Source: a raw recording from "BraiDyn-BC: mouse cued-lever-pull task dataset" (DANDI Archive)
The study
25 water-restricted, head-fixed mice learned over 15 sessions to pull a lever with the right forelimb within 1 s of a tone and hold it for water, while the dorsal cortex was imaged.

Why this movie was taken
It is one excerpt of many, collected to relate cortex-wide activity to movement and learning; it was not chosen for its content and may be uneventful. Awake female, VGluT1-Cre::Ai162, 207 days old; 28 of 281 trials rewarded that session. GCaMP6s in excitatory neurons, seen through intact skull, reports population calcium, not single cells. Left panel: blue-excited fluorescence, fixed contrast. Right panel: blue minus violet dF/F (brighter = more active), against each pixel's 25th percentile in the clip, -7.8% (black) to +34.8% (white); some blood-flow signal remains on vessels. Olfactory bulbs top, visual cortex bottom, left hemisphere left. 199 frames, 0-59.4 s, about 0.3 s apart, each averaging 9 raw frames, so faster changes blur. No scale. Tones (0.2 s): missed at 3.9, 8.8, 13.7, 20.4, 25.1, 31.3, 35.8, 48.3, 57.4 s; successful at 40.5 s, water at 41.3 s. Lever pulled 14.9-15.3, 16.0-16.4, 27.4-27.7, 41.3-43.1, 44.0-44.5, 51.5-52.1, 52.7-53.7 s; licks 4.5, 14.6-15.2, 26.4-26.9, 41.2-43.1, 51.5-52.1 s.

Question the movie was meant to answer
Does activity across the dorsal cortex change around tones, lever pulls, licks, water or body movement, and if so where and when?

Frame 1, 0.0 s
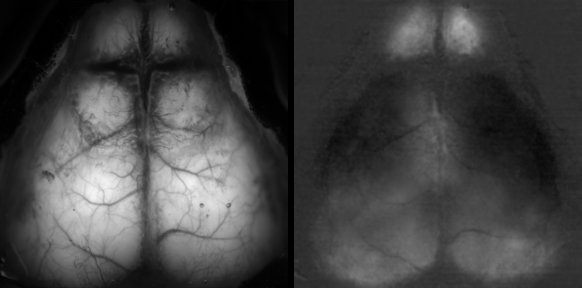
The excitatory neurons of this mouse's dorsal cortex and olfactory bulbs carry GCaMP6s, so when a local population fires, calcium enters the cells and fluorescence rises, outlasting the spikes by up to a second or so. Through the skull, each patch sums many cell bodies and much neuropil. Frontal motor areas, which help plan and drive forelimb and tongue movements, lie behind the bulbs; somatosensory cortex sits lateral and behind them, retrosplenial cortex along the posterior midline, and visual cortex at the back. Long-range and callosal connections usually keep the two hemispheres in step. The task asks whether a tone recruits these areas into a lever pull, and what licking and water add; with 28 of 281 trials rewarded, this mouse rarely turns tone into a successful pull.

Now, almost 4 s before the first tone and with no pull or lick, the sensorimotor cortex is quiet: lateral frontal and somatosensory regions on both sides lie at or below their own low-activity baseline. Visual and retrosplenial cortex are modestly raised, and the bulbs are most active, perhaps because sniffing or ambient odour is driving their mitral and tufted cells. The load sensor reads 0.6 of the session average over these 2 s, so this looks like quiet wakefulness; whisking, which that sensor may miss, and residual blood-volume signal could still contribute.

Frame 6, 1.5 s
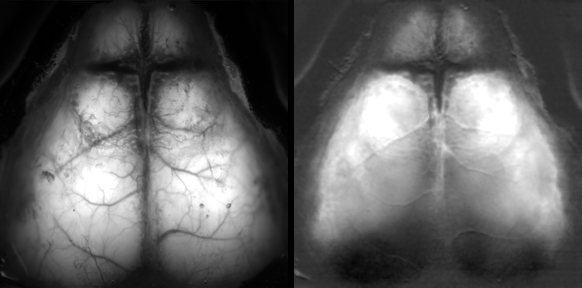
Excitatory populations across frontal motor and somatosensory cortex fire together in a large, bilateral burst, although no tone, lever pull or lick has occurred. Visual and retrosplenial activity ebbs first, sliding below baseline until 1.2 s. Lateral frontal areas rise weakly at 0.9 s and partly subside, before surging from about 3% to 35% within one 0.3 s step. The lateral somatosensory strips join strongly and medial parietal cortex moderately, while visual cortex stays low, so this is not a uniform brightening.

A struggle or postural shift is an unlikely trigger, because body load over these 2 s is only 0.6 of the session average. Whisking or jaw movement too small for the load sensor remains possible, but an internally generated burst of recurrent firing fits better; in quiet, awake mice cortical populations show large, slow, synchronous fluctuations (PMC6331430). Callosal links and shared thalamic or neuromodulatory drive could synchronise the hemispheres. The sharpened vessels and tissue edges come from a shift of about a quarter of a pixel, far too small to make a 30% rise. The bulbs dim only slightly.

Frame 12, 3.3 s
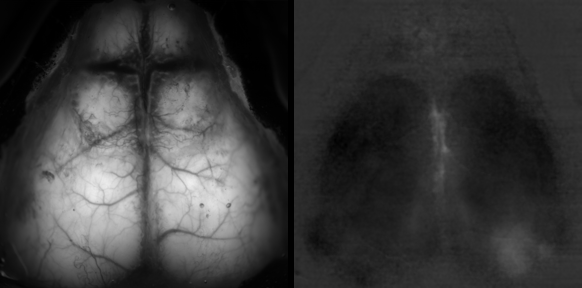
Excitatory cells across the dorsal cortex fall almost silent, fire together a second time, then fall silent again, still without a tone, pull or lick. The first burst fades to near baseline by 2.1 s. The second, at 2.4 s, is somewhat weaker in frontal cortex but spreads further back, through parietal cortex into the fringe of visual cortex, before it too collapses by 3.0 s.

Two bursts 0.9 s apart, each over within about 0.6 s and ending in widespread quiet, with body load still low (0.7 of the session average), point to a cortical rhythm in which recurrent excitation recruits many areas and then gives way to inhibition and adaptation. Their layout, strongest in anterolateral cortex, symmetric and nearly sparing visual cortex, also matches the epileptiform events described in some GCaMP6 lines, which recur after a refractory 0.5-1 s (PMC5604087). At 3.3 s, frontal and lateral somatosensory cortex undershoot their baseline, though delayed blood-volume change may add to this. A patch of right visual cortex rises alone, showing that local activity can escape the callosal symmetry. The bright midline strip probably reflects the sagittal sinus.

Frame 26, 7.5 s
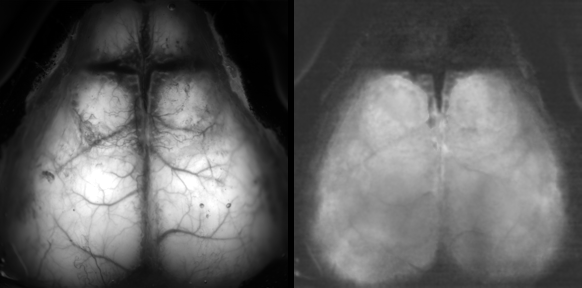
The cortex keeps alternating between widespread firing and quiet, and the missed tone at 3.9 s does not lead to a pull. The visual patches, rising since 3.3 s, become bilateral, and retrosplenial cortex joins them while the somatosensory-parietal belt stays suppressed. Lateral frontal cells, below baseline at 3.6 s, rise within the 0.3 s that contains the tone and reach nearly 30% at 4.2 s, with the lateral somatosensory strips. A sound-driven or preparatory response is therefore possible, although bursts of similar layout had already occurred without a tone.

That burst is fading as the mouse licks at 4.5 s, so the lick does not start it. By 5.4 s frontal and somatosensory cortex fire strongly again, sparing visual cortex, and fall silent by 6.0 s. A broader burst at 6.3-6.6 s and another at 7.5 s engage nearly the whole dorsal cortex, visual areas included, separated by quiet at 7.2 s and with no logged event nearby.

The 5.4 s burst could include orofacial feedback, but body load is only about average (0.9-1.1), and the repetition at roughly 1 s intervals favours an internally generated rhythm, perhaps drowsy slow waves or abnormal synchrony, over a chain of movements.

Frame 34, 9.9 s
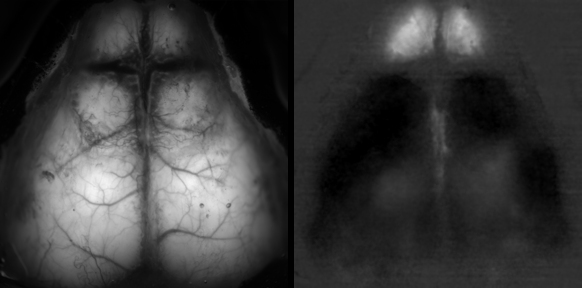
The cortex fires twice more in quick succession, then drops into the deepest quiet so far, and the missed tone at 8.8 s brings no pull or lick. The 7.5 s burst has faded almost to baseline by 8.1 s. At 8.4 s frontal and lateral somatosensory cells fire again while medial parietal cortex lags, and by 8.7 s nearly all areas join. Because frontal cortex was already active before the tone, this surge cannot be called a sound response.

By 9.0 s most of the signal is gone, and by 9.6 s frontal and lateral somatosensory cortex lie well below baseline. Paired medial somatosensory-parietal and visual patches linger, then dim. Here the load sensor records the strongest body movement of the clip, 2.7 times the session average over 8-10 s, so limb and trunk feedback may sustain those medial patches while frontal cortex falls silent through inhibition and adaptation.

The bulbs rise from 5% to over 20% as the cortex falls, and stay high. Sniffing that accompanies or follows the movement could drive them; a blood-volume effect is possible.

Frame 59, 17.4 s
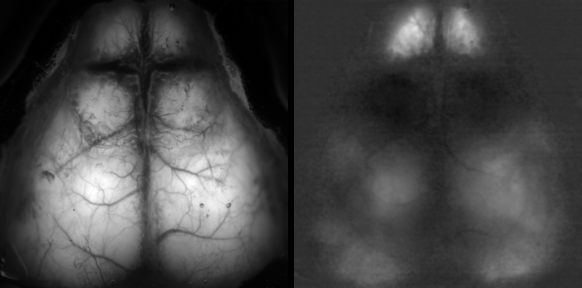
Activity shifts from frontal motor areas towards the back of the cortex as the mouse starts pulling and licking. Before that, the quiet deepens until 10.5 s; frontal and lateral somatosensory populations then fire at 11.1 s and reach another intense bilateral burst at 12.0-12.3 s with no logged event and body load at only 0.7 of average. Within a second the balance reverses: visual and retrosplenial cortex surge at 13.2 s, stronger on the left, while lateral somatosensory cortex undershoots. This precedes the missed tone at 13.7 s, after which only patches of parietal and somatosensory cortex remain raised.

At 15.0 s, during licking and the first pull, somatosensory and parietal cells are active on both sides, with moderate frontal and visual activity. During the second pull, at 16.2 s, frontal cortex is back at baseline while paired medial somatosensory-parietal and visual areas stay raised; by 17.4 s frontal cortex has sunk below baseline. Body load is high throughout (2.3, then 1.5), so limb and postural feedback plus arousal probably drive the posterior pattern. The left hemisphere, opposite the pulling limb, shows no advantage, so the largest frontal bursts do not mark lever pulls. The bulbs brighten from 15.9 s, after movement as before.

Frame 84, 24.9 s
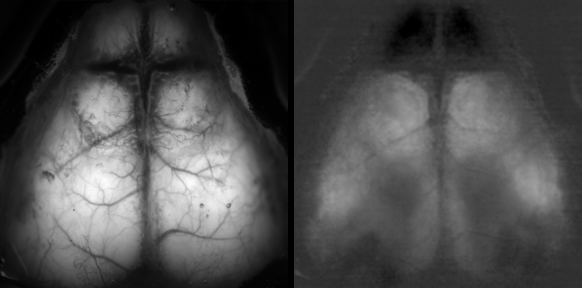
Activity moves from the back and lateral edges of the cortex to frontal motor and anterior somatosensory areas, then towards the midline, all without a pull or lick. At 18.6 and 19.8 s, visual cortex and the lateral margins are modestly active on both sides, and lateral frontal cortex carries a weak signal. Dark midline vessels suggest a blood-volume change, which could exaggerate the medial dip.

After the missed tone at 20.4 s, lateral frontal cells climb step by step from about 8% to 28% at 21.6 s, while the belt behind them is at first suppressed. The timing allows a response to the tone, but a slow rise lasting over a second looks more like preparation, arousal or an internal build-up than a direct auditory volley. Body load is about half the session average, so a large movement is unlikely; orofacial movement without licking is another candidate.

Lateral frontal activity stays high, peaking again at 22.8 s and weakening by 23.7 s. By 24.9 s, as the next tone arrives, medial frontal, retrosplenial and lateral somatosensory populations share the activity. The bulbs fall below baseline as the frontal rise builds, but at 19.8 s they were raised alongside mild frontal activity, so their opposition is not strict.

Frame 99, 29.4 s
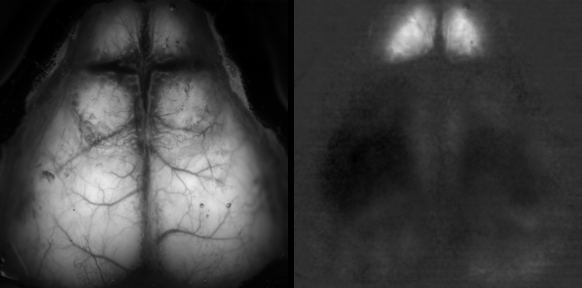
Frontal motor and lateral somatosensory populations surge around licking, then activity moves backwards and the cortex falls quiet. Just after the missed tone at 25.1 s, retrosplenial cortex doubles to about 14% and medial frontal cortex gains slightly, but both have subsided by 25.8 s; one brief rise cannot be assigned to the sound. Medial frontal and lateral somatosensory cells rise at 26.1 s, just before the lick at 26.4 s, and then peak, with the somatosensory strip clearly stronger on the left. This order fits preparation or movement of the face as well as tongue feedback.

At 27.0 s, before the pull, frontal activity is already weakening while somatosensory, parietal and visual populations share a broader signal. Just after the pull, at 27.9 s, frontal cortex is near baseline and paired medial somatosensory-parietal and visual patches remain. This repeats the posterior shift around the earlier pulls; the similar retreat at about 9 s came without a pull but with the strongest body movement. High body load here too (2.0) suggests that the shift follows body movement in general.

By 29.4 s somatosensory cortex undershoots, more deeply on the left, opposite the pulling limb. Limb-related suppression is possible, as is uneven blood-volume change. The bulbs brighten as the cortex dims, again after movement.

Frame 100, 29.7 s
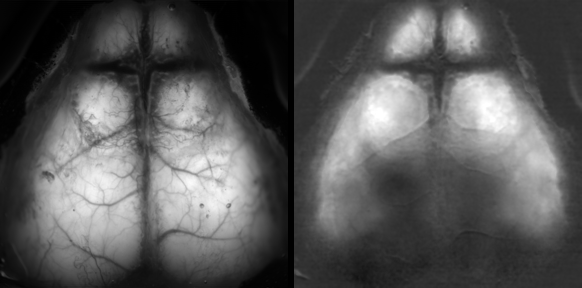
Excitatory cells in frontal motor and lateral somatosensory cortex go from quiet to an intense bilateral burst within one 0.3 s step, with no pull or lick and 1.6 s before the next tone. The burst peaks above 30% in the lateral part of frontal cortex and runs back along both lateral strips, while visual cortex stays low and a medial somatosensory-parietal patch, darker on the left, remains near baseline.

The lateral somatosensory cortex that was undershooting at 29.4 s is now active. Blood volume normally changes too slowly for such a reversal, so synchronous firing is the likelier main cause. The map matches the 1.5 and 12.3 s bursts more closely than the licking at 26.4 s, which was strongest in medial frontal and left posterolateral somatosensory cortex. Body load is only about average (1.1), and the sharpened edges again reflect a fifth-of-a-pixel shift, so neither shows a large movement. Rebound from the preceding quiet or an internal cycle is plausible; whisking or jaw movement without a logged lick is not excluded.

The bulbs stay bright through this surge, further weakening the idea that they oppose frontal cortex.

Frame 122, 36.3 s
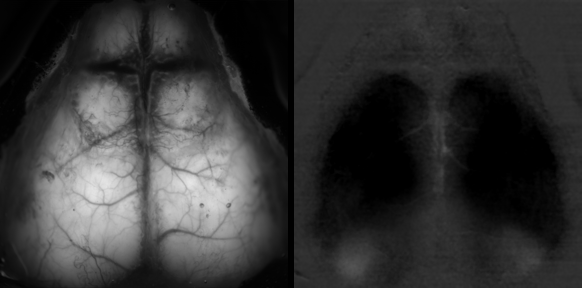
Excitatory cells run through two more cycles of firing and silence without a pull or lick. The 29.7 s burst has already given way to widespread undershoot by 30.9 s. Around the 31.3 s tone, parietal and visual populations recover towards baseline, but lateral somatosensory cortex stays suppressed. At 32.1 s, 0.8 s after the tone, lateral frontal cortex jumps on both sides from below baseline to about 21% within one step; the delay suits an arousal or preparatory response better than a direct sound response, and earlier bursts had no tone, so an internal cycle is equally possible. The activity then spreads back as an arc by 33.0 s, settles in posterolateral somatosensory cortex at 33.6 s and fades.

At 35.1 s, before the next tone, frontal, somatosensory, parietal and retrosplenial cells fire together. By 36.3 s most of them are in the deepest quiet so far on both sides, while lateral visual patches stay raised. The collapse began before the 35.8 s tone, so it need not be sound-evoked; inhibition and adaptation are probable, with blood volume perhaps deepening it. The 8.8 and 25.1 s tones met active cortex and were also missed, so quiet alone cannot explain the failures. Body load is low (0.6-0.9) throughout.

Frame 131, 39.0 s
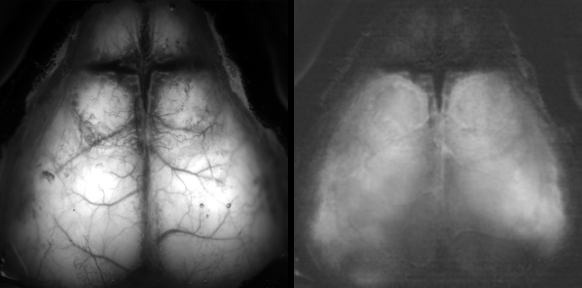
Excitatory cells climb out of the deep quiet and run through three different bilateral patterns, with no pull or lick. Visual cortex fires first and alone: at 36.9 s it flashes to about 29% on the left and 15% on the right within one step, while the rest of the cortex is only just back at baseline. By 37.2 s that flash has halved as frontal and lateral somatosensory cells join, and by 37.8 s activity has left visual cortex for frontal and retrosplenial areas, then fades. The medial frontal emphasis differs from the lateral frontal rises near the 3.9 and 20.4 s tones, and the sequence begins over a second after the 35.8 s tone, so a sound-evoked reading is weak.

At 38.4 s a weak posterolateral somatosensory patch rises on the right. By 39.0 s the previously suppressed belt fires strongly with frontal cortex on both sides, brightest posterolaterally on the right, while visual and retrosplenial cortex are largely spared. Whisker or body feedback, perhaps stronger from the left side, is plausible, though body load is only average; an internal wave starting on the right would also fit. The surge comes 1.5 s before the successful tone, so it is not a response to it.

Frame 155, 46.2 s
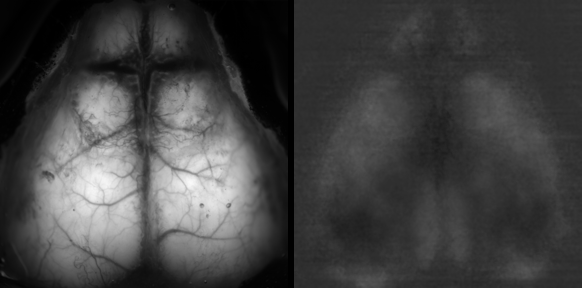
The mouse turns a tone into a rewarded pull without the largest cortical burst of the clip. By 40.2 s, before the 40.5 s tone, the 39.0 s surge has given way to strong firing in visual cortex on both sides, with a midline band also active; frontal and somatosensory cortex are low. This pattern is therefore not a response to the tone.

At 41.4 s, just after licking, pulling and water begin, frontal and lateral somatosensory populations are only moderately active. By 42.6 s, activity concentrates in paired medial somatosensory-parietal patches, probably limb and trunk areas receiving touch and postural feedback. They persist at 43.8 s, between pulls, dimming more on the left. Frontal cortex stays weak, supporting the posterior shift seen around earlier pulls.

The bulbs brighten through 43.8 s, possibly from sniffing, and stay bright at 45.0 s as lateral frontal cortex fires after the second pull. By 46.2 s both have faded, and posterolateral cortex undershoots.

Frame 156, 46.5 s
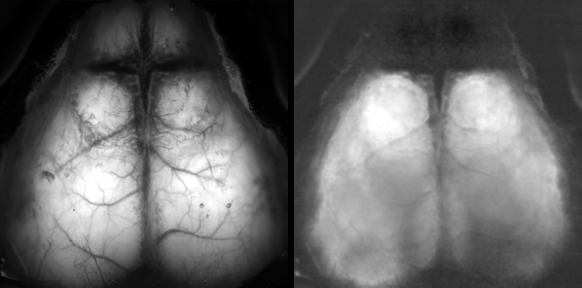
Excitatory populations across nearly the whole dorsal cortex fire together, going from near baseline to one of the clip's strongest bursts within a single 0.3 s step. No pull or lick is logged, and the next tone is 1.8 s away. Frontal motor cortex leads in strength on both sides, reaching the top of the range on the left. Lateral somatosensory cortex joins strongly, including the posterolateral areas that were undershooting, while medial somatosensory-parietal cortex rises less. Visual cortex is also recruited, more on the left, unlike in the 1.5 and 29.7 s bursts.

Such a sudden, broad rise probably reflects synchronous recurrent firing triggered internally, because body load over these 2 s (0.5) is among the lowest of the clip; whisking could still escape the load sensor. The left bias lies opposite the trained forelimb, but without a logged pull it cannot be tied to that limb. The tissue edges sharpen through a shift of only a tenth of a pixel, which explains neither the burst nor its asymmetry. The bulbs drop by about 5% at the same moment, a small change that may reflect reduced olfactory drive.

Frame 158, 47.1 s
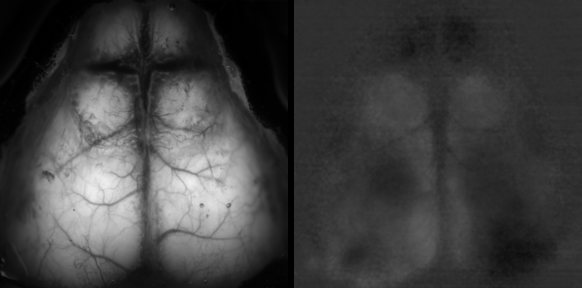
Excitatory populations across the dorsal cortex stop firing together almost as abruptly as they started, with no pull or lick and 1.2 s left before the next tone. The burst is already roughly halved by 46.8 s and nearly gone by 47.1 s. Frontal motor cortex and the medial parietal-retrosplenial strips stay slightly above baseline, while a left somatosensory patch and lateral visual patches on both sides undershoot, most deeply on the right, where visual cortex had joined the burst least.

A fall this fast for GCaMP6s implies that the firing was brief and ended nearly everywhere at once, probably through inhibition and adaptation, as in the earlier burst-then-silence cycles. The course is nearly the same as at 1.5 and 29.7 s: a one-step rise, about two-thirds left after 0.3 s, little after 0.6 s. Such stereotypy, with little body load, suits a network event better than varied movements.

The bulbs stay slightly below baseline after the cortex has fallen, so their dip does not simply mirror cortical firing; reduced olfactory drive or a slower blood-volume change is plausible.

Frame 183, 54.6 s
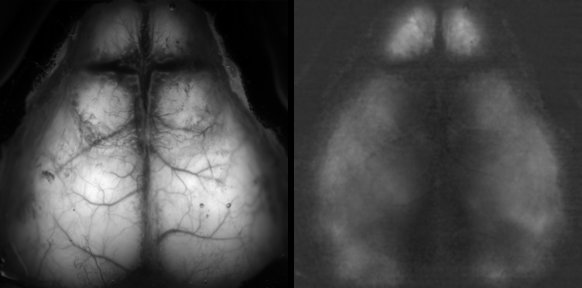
Excitatory cells fire one more burst before the tone, then are recruited broadly around a pull with licking, and activity retreats from frontal cortex during a second pull. The burst comes at 47.4 s, 0.9 s after the last: frontal cortex and the lateral strips jump to about 25% while visual cortex sinks below baseline. The missed tone at 48.3 s meets only its tail, and by 48.9 s nearly the whole cortex is in one of the clip's deepest silences.

Frontal, retrosplenial and somatosensory populations rise again from 50.1 s and dip at 51.0 s. As licking and pulling begin, at 51.3 s, visual cortex flashes, twice as strongly on the right (29%), and by 51.9-52.2 s frontal, lateral somatosensory and visual cells are moderately active on both sides. The earlier rise could be preparation, but similar rises occur without pulls.

During the second pull, at 53.4 s, frontal cortex is low and paired medial somatosensory-parietal patches dominate, as at 42.6 s, fitting limb and postural feedback while body load is raised (1.7). By 54.6 s activity has moved to lateral frontal and somatosensory strips while the midline dims. The bulbs brighten during and after the pulls, as they did around the 44.0 s pull, perhaps from sniffing.

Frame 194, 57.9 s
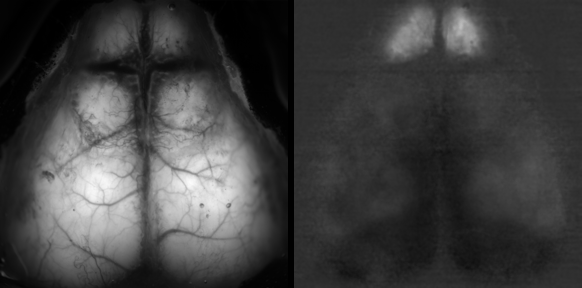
Excitatory cells run through another rise and fall without a pull or lick, and the missed tone at 57.4 s brings no clear added response. By 55.2 s the lateral activity has collapsed, leaving weak frontal firing while the medial somatosensory-parietal belt undershoots; by 55.8 s most of the cortex is near baseline. A moderate bilateral rise follows, strongest at 56.7-57.0 s in frontal and lateral somatosensory cortex. In the 0.3 s that contains the tone it weakens frontally, so whether the decline began before the sound cannot be resolved, but no area rises with it. At 57.9 s only a faint right somatosensory-parietal signal remains, while retrosplenial and visual cortex dip below baseline. Body load is below average (0.7-0.8), so this fits a self-generated cycle ended by inhibition and adaptation.

The bulbs fall with the cortex, rise with it from 56.1 s, then stay bright as it dims. This independence favours a separate drive, perhaps sniffing, over simple opposition; their rise also precedes the tone.

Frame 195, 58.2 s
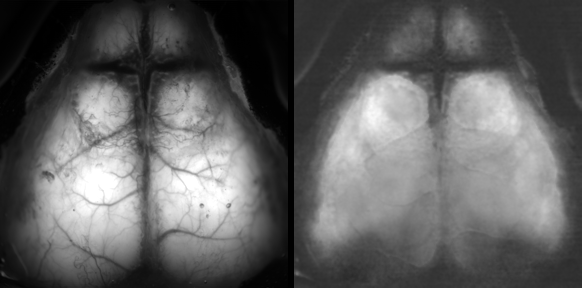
Excitatory populations across frontal motor, somatosensory and parietal cortex jump from near silence to one of the clip's stronger bilateral bursts within one 0.3 s step. Lateral frontal cortex is brightest, especially on the left, and both lateral strips join back to their posterolateral ends. Medial parietal and retrosplenial areas rise moderately from their dip, while most of visual cortex stays near baseline, much as in the 1.5 and 29.7 s bursts.

This burst comes 0.8 s after the missed tone, with no pull or lick. Cortex was still quiet at 57.9 s, half a second after tone onset, so a direct sound response is unlikely. The 32.1 s burst followed its tone by the same delay, so a late arousal or preparatory response is possible, but similar bursts occurred without tones and body load is about average (0.9), favouring an internal cycle.

The bulbs, already dimming at 57.9 s, fall by about half. Edges sharpen even outside the brain, where only a whole-image shift of a tenth of a pixel can be at work; that is too small to cause the burst, the left bias or the bulb decrease.

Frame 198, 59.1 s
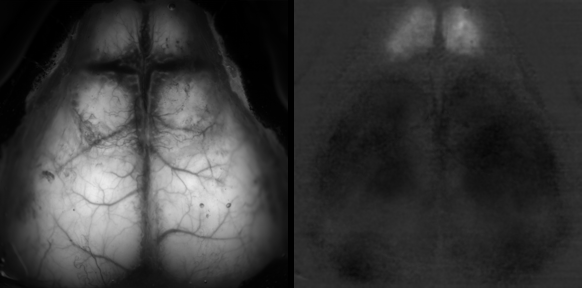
Excitatory populations end this burst in stages and finish in a shallow, widespread undershoot, still without a pull or lick after the 57.4 s tone. At 58.5 s lateral frontal cortex has lost about a third of its signal, while the posterolateral somatosensory ends lose least on both sides. By 58.8 s most of the cortex is near baseline, and paired visual patches dip well below it. By 59.1 s those patches have partly recovered, while frontal and somatosensory cortex undershoot on both sides, deepest in right somatosensory cortex, but only about half as far as at 36.3 or 48.9 s.

Inhibition and adaptation probably explain the late somatosensory quiet. The visual patches barely joined the burst yet went low first, much as they were low at 47.1 s, so fatigue from their own firing is an unlikely cause; network suppression or blood-volume change fits better.

The bulbs stay dim through 58.8 s, after the sharpened edges have gone, and only begin to brighten at 59.1 s. Their drop therefore outlasts any image shift and probably reflects less olfactory drive, or a slower blood-volume change. The burst resembles the earlier untriggered cycles more than a tone-driven action.

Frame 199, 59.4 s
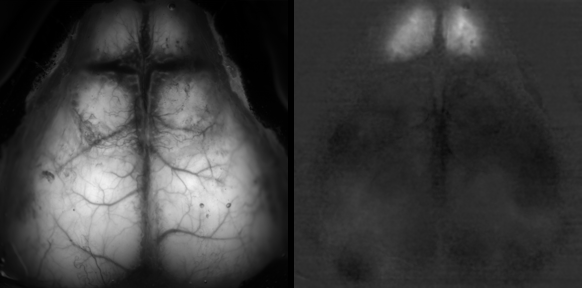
Excitatory populations begin to climb out of the post-burst silence, from the inside outward and towards the back. Medial somatosensory cortex, including the deep right-sided patch, recovers most of the way to baseline, and parietal cortex reaches it or slightly above on both sides. Frontal cortex lifts only slightly, and the lateral somatosensory margins stay low, more extensively on the right, as does a small left visual patch. Release from inhibition and adaptation probably allows this, with posterior areas recovering first as they did after the quiet at 30.9 s. The midline vessel darkens meanwhile, so a blood-volume change may shape part of the pattern.

The bulbs keep brightening while the cortex is still low; renewed sniffing is plausible.

No pull or lick follows the last tone. Across the clip, paired medial somatosensory-parietal activity goes with pulls and with body load, but the largest frontal bursts mostly occur without them and while body load is average or low, and no consistent tone response stands out.

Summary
Excitatory neurons across the dorsal cortex share long-range, callosal and subcortical connections, so distant areas can fire together; GCaMP6s reports this as summed population calcium. In this mouse, the cortex alternated between bilateral activity and widespread quiet. Intense frontal and lateral somatosensory bursts, at 1.5, 2.4, 12.3, 29.7, 46.5, 47.4 and 58.2 s, came without a logged pull or lick, and body load over each 2 s period was low to average (0.5-1.1). Most rose within 0.3 s and were nearly gone 0.6 s after their peak. Visual cortex flashed separately at 13.2, 36.9, 40.2 and 51.3 s. Deep quiet followed activity at about 10, 36.3 and 48.9 s, probably through inhibition and adaptation, with some blood-volume contribution.

Licking at 26.4 s accompanied strong medial frontal and lateral somatosensory activity, and licking with a pull at 52 s moderate activity. During or after pulls, activity settled in paired medial somatosensory-parietal patches (16.2-17.4, 27.9, 42.6 and 53.4 s), perhaps reflecting limb and postural feedback. The one rewarded pull, at 41.3 s, drew only moderate frontal activity. The olfactory bulbs followed a partly separate course, often brightening after movement.

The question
The movie answers this partly. Body movement and pulls have the clearest correlate: medial somatosensory-parietal activity averaged about 12% during pulls against 4% otherwise, and followed the load sensor across 2 s periods (r about 0.7), although most of the high-load periods contained pulls. Lateral somatosensory cortex was higher during licks. Frontal cortex was not raised during pulls and tended, if anything, to run against body load, so the large frontal bursts are not a signature of body movement; whisking and facial movement were not available here.

No consistent tone response stands out: averaged over ten tones, no area changed beyond chance. Lateral frontal cortex rose after the 3.9, 20.4, 31.3 and 57.4 s tones, but at delays from under 0.3 to about 0.8 s, was already active before others, and burst without tones. Water arrived at 41.3 s with pulling and licking, so its effect cannot be separated. Learning cannot be judged from one excerpt.

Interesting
1. Bilateral bursts and silences recur, sometimes 0.9 s apart (1.5 and 2.4 s; 46.5 and 47.4 s). The same mouse resting on another day, without tones, pulls or licks, shows similar bursts; a lever-engaged clip of this mouse and a clip of another mouse show few, which suggests dependence on state. They could be slow waves of quiet wakefulness (PMC6331430) or the abnormal synchrony reported in some GCaMP6 lines, which shares their anterolateral, symmetric layout (PMC5604087; Ai162 was not among the genotypes checked there). I am confident of the pattern, not its cause. Face video with electrophysiology, and other indicator lines, would separate these.

2. Frontal cortex weakens while medial somatosensory-parietal patches persist around pulls (17.4, 42.6 and 53.4 s), and a weaker form follows at about 9 s, without a pull but with the clip's strongest body load. This could be feedback from limbs and trunk rather than anything specific to the lever. Confidence is moderate, since movements were few. Averaging many pulls, comparing passive lever and body displacement and silencing frontal cortex would test it.

3. The bulbs stay bright both when frontal cortex is suppressed (17.4 s) and when it bursts (29.7 s), and follow body load about 2 s later, suggesting a separate drive such as sniffing after movement. Their independence is fairly clear, but the drive is a guess; blood volume could also lag movement. Respiration recording, controlled odours and a calcium-insensitive fluorophore would test it.

